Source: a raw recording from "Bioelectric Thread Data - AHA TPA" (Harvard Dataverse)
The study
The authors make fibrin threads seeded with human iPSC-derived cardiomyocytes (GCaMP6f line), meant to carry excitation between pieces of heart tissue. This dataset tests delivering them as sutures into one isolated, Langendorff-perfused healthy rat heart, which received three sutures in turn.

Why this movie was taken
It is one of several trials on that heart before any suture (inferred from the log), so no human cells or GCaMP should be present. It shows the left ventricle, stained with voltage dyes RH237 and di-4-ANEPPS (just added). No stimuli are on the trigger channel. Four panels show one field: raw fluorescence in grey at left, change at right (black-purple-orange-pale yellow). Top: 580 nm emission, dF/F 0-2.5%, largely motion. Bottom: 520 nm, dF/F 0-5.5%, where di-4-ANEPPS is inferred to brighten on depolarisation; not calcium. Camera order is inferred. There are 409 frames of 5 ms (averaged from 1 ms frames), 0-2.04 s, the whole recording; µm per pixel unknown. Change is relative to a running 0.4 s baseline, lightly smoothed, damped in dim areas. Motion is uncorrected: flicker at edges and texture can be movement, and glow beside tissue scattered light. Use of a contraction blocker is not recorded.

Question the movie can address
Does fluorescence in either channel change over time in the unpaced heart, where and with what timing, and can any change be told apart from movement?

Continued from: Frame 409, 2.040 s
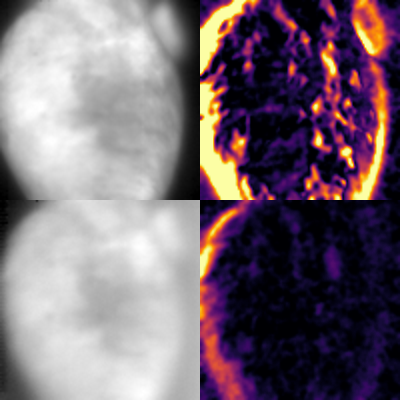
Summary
This isolated rat heart drove itself at about 226 beats per minute, with one atrial beat for every ventricular beat. The appendage, probably left atrial, flashed at 0.020, 0.280, 0.545, 0.815, 1.080, 1.350, 1.615 and 1.870 s. The ventricle followed each time by about 65 ms, starting near 0.080, 0.345, 0.605, 0.875, 1.145, 1.410, 1.680 and 1.935 s. Atrial rhythm with AV nodal delay is therefore well supported; the sinus node itself is out of view. In every beat the central-to-lower and appendage-side wall depolarised first and the opposite flank 5-10 ms later, as expected from Purkinje-fed entry plus gap-junction spread. Half the local signal was lost in about 15 ms and most within 30 ms, consistent with potassium-driven repolarisation. A small shift of the wall away from the base began about 10 ms after each activation, and the appendage's 580 nm brightness peaked about 110 ms after it; these probably report contraction and its pull on the atrium. The large sideways movement in the kymograph is mostly sway of the whole heart. It is weak over the first two beats because the heart really moved less, not only because of the baseline.

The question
Mostly yes. Both channels change with each unpaced beat. At 520 nm a smooth signal fills the appendage briefly, then crosses the ventricular wall every 265 ms or so; frames at 0.080-0.090, 0.345-0.350, 0.875-0.885 and 1.680-1.685 s show its spread. At 580 nm a small rise of about 0.3-0.4% over the first region appears with the 520 nm upstroke, so that channel carries some voltage. Its main content is margins and fixed patches alternating between two positions (0.545 and 1.525 s), with weaker 520 nm copies. Both margins move together and their separation is nearly constant, so this is motion of the heart as a whole. The two separate best at 1.680-1.685 s, when voltage spreads while the sway is at its turning point. Separation is only partial at the edges and in the low late signal, so full action potential duration cannot be measured.

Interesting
First, the same broad region leads in all eight beats, after the same AV delay. It may overlie a fixed Purkinje breakthrough. I am confident of the order, less of the cause. Activation maps from the 1 ms frames, repeated with epicardial pacing, would test it.

Second, the half-amplitude duration is nearly the same, about 14-16 ms, where the wall fires first and where it fires last, so activation order may largely set repolarisation order across this surface. Confidence is low to moderate, because the differences are within a frame or so, the first region gives a weaker signal throughout, and motion distorts the fading. Ratiometric recording under full contraction block would test it, and blocking transient outward current would show that current's part.

Third, the sway is not a simple readout of contraction. In the third to sixth beats it reversed 40-70 ms before ventricular activation, and by the seventh and eighth it reversed almost with it. In two other unpaced recordings of this heart it ran at about 0.37 s per cycle while beats came every 0.27-0.31 s. The suspended heart may swing at its own rate, pushed by its beats. The mismatch is fairly secure; the cause is a guess. Recording ventricular pressure, or restraining the heart gently, would separate sway from contraction and allow relaxation to be timed.

